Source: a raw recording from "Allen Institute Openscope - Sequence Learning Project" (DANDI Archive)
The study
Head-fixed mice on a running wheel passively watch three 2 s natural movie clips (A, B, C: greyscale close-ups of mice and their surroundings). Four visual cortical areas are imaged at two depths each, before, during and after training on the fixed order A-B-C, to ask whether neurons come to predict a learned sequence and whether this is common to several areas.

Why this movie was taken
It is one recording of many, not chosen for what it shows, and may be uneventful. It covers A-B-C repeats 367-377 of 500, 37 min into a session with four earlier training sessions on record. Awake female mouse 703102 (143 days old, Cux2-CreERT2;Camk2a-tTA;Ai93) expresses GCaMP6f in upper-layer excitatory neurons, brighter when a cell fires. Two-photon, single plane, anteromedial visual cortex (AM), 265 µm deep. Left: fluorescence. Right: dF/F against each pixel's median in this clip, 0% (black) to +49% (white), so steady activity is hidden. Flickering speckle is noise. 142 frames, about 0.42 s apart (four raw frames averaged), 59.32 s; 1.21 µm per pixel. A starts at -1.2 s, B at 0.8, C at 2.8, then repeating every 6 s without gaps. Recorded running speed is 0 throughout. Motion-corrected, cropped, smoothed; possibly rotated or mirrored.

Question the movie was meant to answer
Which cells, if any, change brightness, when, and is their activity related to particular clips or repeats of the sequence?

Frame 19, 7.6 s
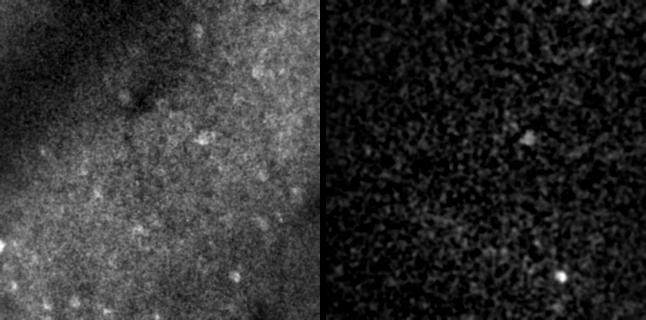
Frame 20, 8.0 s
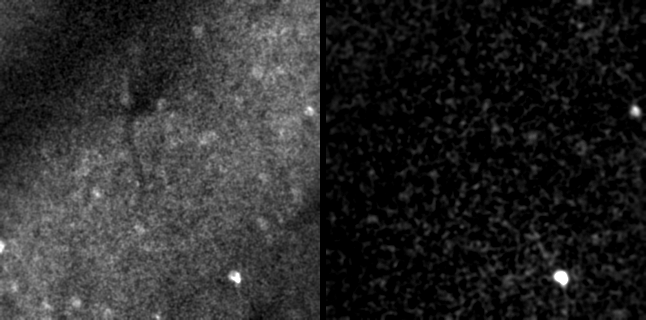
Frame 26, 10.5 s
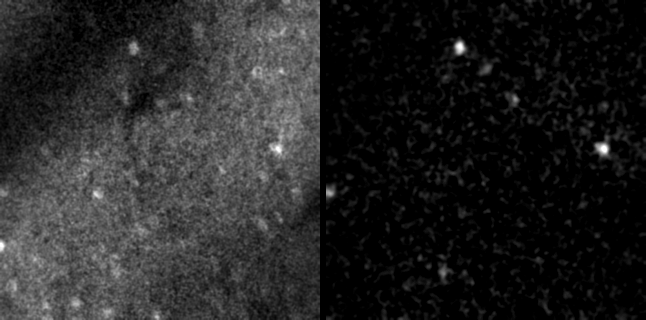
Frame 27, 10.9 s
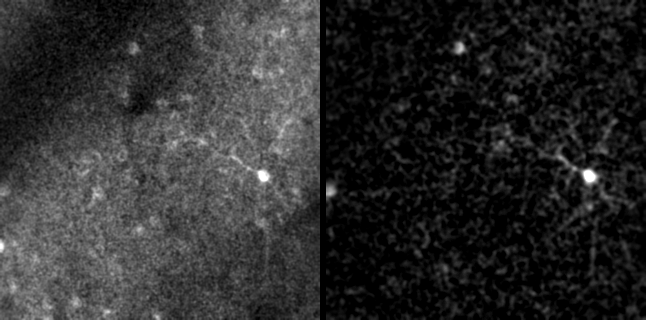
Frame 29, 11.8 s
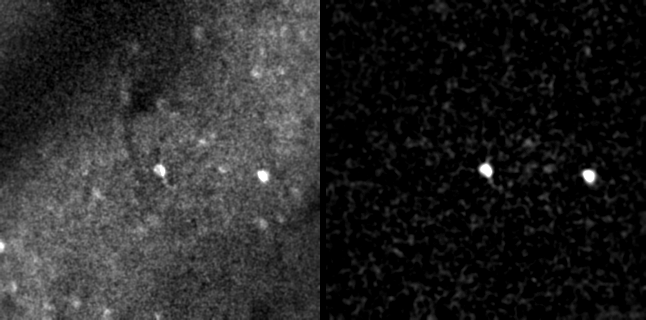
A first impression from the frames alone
Diffuse neuropil calcium marks every start of B more reliably than any soma. Seen: the haze rises by about 2-3% in the first second or so of all ten Bs, with smaller and less regular rises near A onset. The B-active somata change from pass to pass, and the rise occurs even when earlier B cells are quiet (31.6, 37.4, 49.6 s). Inference: a dependable input, possibly long-range axons plus subthreshold or dendritic calcium, is converted into variable somatic output. Learned order is not required, since the notes report the same profile in random order. Screen light leak is not fully excluded.

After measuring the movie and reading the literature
Clip-locked haze is additive light, probably from the screen
The whole picture brightens at each of ten starts of clip B, but by nearly the same absolute amount inside a dark blood-vessel shadow as in brain tissue, so most of it is light added to the image, probably from the stimulus screen, and not nerve activity.

What could not be tested comes first: there was no luminance trace for the clips, no recording with the laser blocked and no detector zero, so the screen as light source is inferred.

The first reader saw haze between cells brighten at all ten starts of clip B and read it as dependable calcium input to AM turned into unreliable firing. The brightening is there: tissue without somata rises at 10 of 10 Bs, by 1.4-4.9% [14]. The calcium reading fails the reader's own test. A large vessel shadow in the field also rises at 10 of 10, by 27-57 raw units, and tissue exceeds it by only 5.0 +/- 3.9, in 6 of 10 [14]. From the dimmest to the brightest eighth of the field the step stays at 45-51 units [10]. A uniform offset takes 46.8 units and a part proportional to brightness 1.8 +/- 3.3; an injected proportional rise of that size would have shown as 18-46 [22].

The offset goes with the clip, not its place in a learned order. The vessel waveform from a session seven days earlier predicts the vessel trace here and in a random-order session at r 0.88 each [10, 26], and grey screens lack it [9]. The vessel shadow rises at 10 of 10 and 7 of 7 Bs in those two sessions. Another mouse, same area, shows the waveform at about a tenth of the size (r 0.24, p 0.001); the V1 and LM mice do not [26]. Differences in light shielding between mounts would explain this, but shielding was not examined.

Some measurements go the other way. At A onset, tissue exceeds vessel in 8 of 10 passes here and 9 of 10 in the earlier session (each p 0.027, uncorrected, windows chosen after viewing), so a small real neuropil response to A is plausible. In the random-order session the vessel/tissue ratio is 0.81 with a confidence interval down to 0.63, which alone would not exclude calcium [26]. For B a true response of 1-2% could hide under the light. The LM movie shows that the method detects proportional haze between clips and grey [22, 26], but not among clips there.

With the offset left in, 11 of 101 automatic spots rise at all ten Bs; with it removed, one does and the average is at chance [14]. So the offset, not neuropil, is what beats the somata.

Reliable neuropil responses are known in mouse V1 (PMC5519560 [15]), and screen light in two-photon channels is a known, measured problem (PMC11810773 [25]; PMC3674334 [24]). No paper on this dataset was found [11, 17]. What remains is a caution: in these three movies of mouse 703102, unsubtracted brightness carries a clip-locked offset of a few percent, and vessel pixels can be used to estimate it.

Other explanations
1. Neuropil calcium as the main cause of the B rise: about 4%. Needs a proportional step; found 1.8 +/- 3.3 (6 of 10) in the main movie, -1.1 +/- 1.9 (4 of 10) at 136 d, 7.4 +/- 5.9 (5 of 7) at 141 d [26]. The same measure finds proportional haze in the LM movie when clips are compared with grey (60 units tissue, 25 dark [22]; detrended eta2 0.29, no circular shift of the trace as large), but not among the clips alone there (0.09, p 0.82) [26], so as a control it covers clip against grey only.
2. A small true neuropil response beneath the offset. For B about 40%: the 95% upper limit of tissue minus vessel is near 13 units; if the vessel itself carries 24-67% of a neuropil signal [22], this allows 1.0-2.2% of displayed brightness (about 1.2% at LM's ratio, 0.41). For A about 60%: tissue minus vessel 8.8 +/- 3.6 (8 of 10) and 7.1 +/- 3.0 (9 of 10), each p 0.027 uncorrected; 11.5 +/- 9.7 (4 of 9) in random order [26].
3. Tissue fluorescence scattered into the vessel shadow: about 2%, should be graded with brightness.
4. Clip-locked laser power, gain or z-motion: about 2%; power and gain scale with fluorescence, motion leaves edges, and the B-step map is nearly flat apart from cells [10].
5. Blood-volume change: under 1%; too fast, and proportional.
6. Screen light through the eye and brain, not round the objective: still screen light, not separable here; PMC11810773 detected none by that route in its set-up [25].

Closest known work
PMC11810773 (opened, passages [25]) is nearest: stray light from a flickering monitor measured in two-photon channels (Fig. 2b by its caption); a shielded eyepiece display gave 99.3% less than an unshielded LED monitor, equal to a carefully shielded one. Same: screen light in the calcium channel. Differs: deliberate full-brightness flicker, not natural clips. It cites Kuznetsova et al. 2021 on blue stimuli against stray light (not opened). PMC3674334 (opened, passages [24]): filters the detector and pulses the projector at the scan edge against the same interference, in zebrafish. PMC5519560 (opened, passages [15]): true visual neuropil responses more reliable than somata in mouse V1 with gratings, vessel-lumen signal typically 0.6 of neuropil; the first reader's biological claim is of this known kind. New here: only a caution specific to this mouse's recordings.

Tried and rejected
Tissue mean alone (cannot tell calcium from light). Circular shifts in fixed-order movies (6 s cycle survives shifting: null eta2 0.57 for observed 0.63 [10]); shuffles and the random-order session used instead. Sub-frame latency (limited by averaging). Darkest 1% of pixels (19% clipped [14]). Random-session proportional clip effect: shuffle p 0.002, circular-shift p 0.056 [10]; after removing slow drift eta2 0.23, p 0.09, and among clips 0.16, p 0.16 [26]. An earlier draft's upper limit of 0.7% ignored neuropil signal inside the vessel shadow and is withdrawn, as is its statement that the effect is absent in all other mice. Data handling: four-frame averaging and smoothing blur timing but cannot make a clip-locked rise; contrast is fixed for the movie and was inverted (8-bit, gamma 0.9; 0.5% of pixels clipped low [8]); the right panel was not used. The excerpt is 10 of 500 repeats.

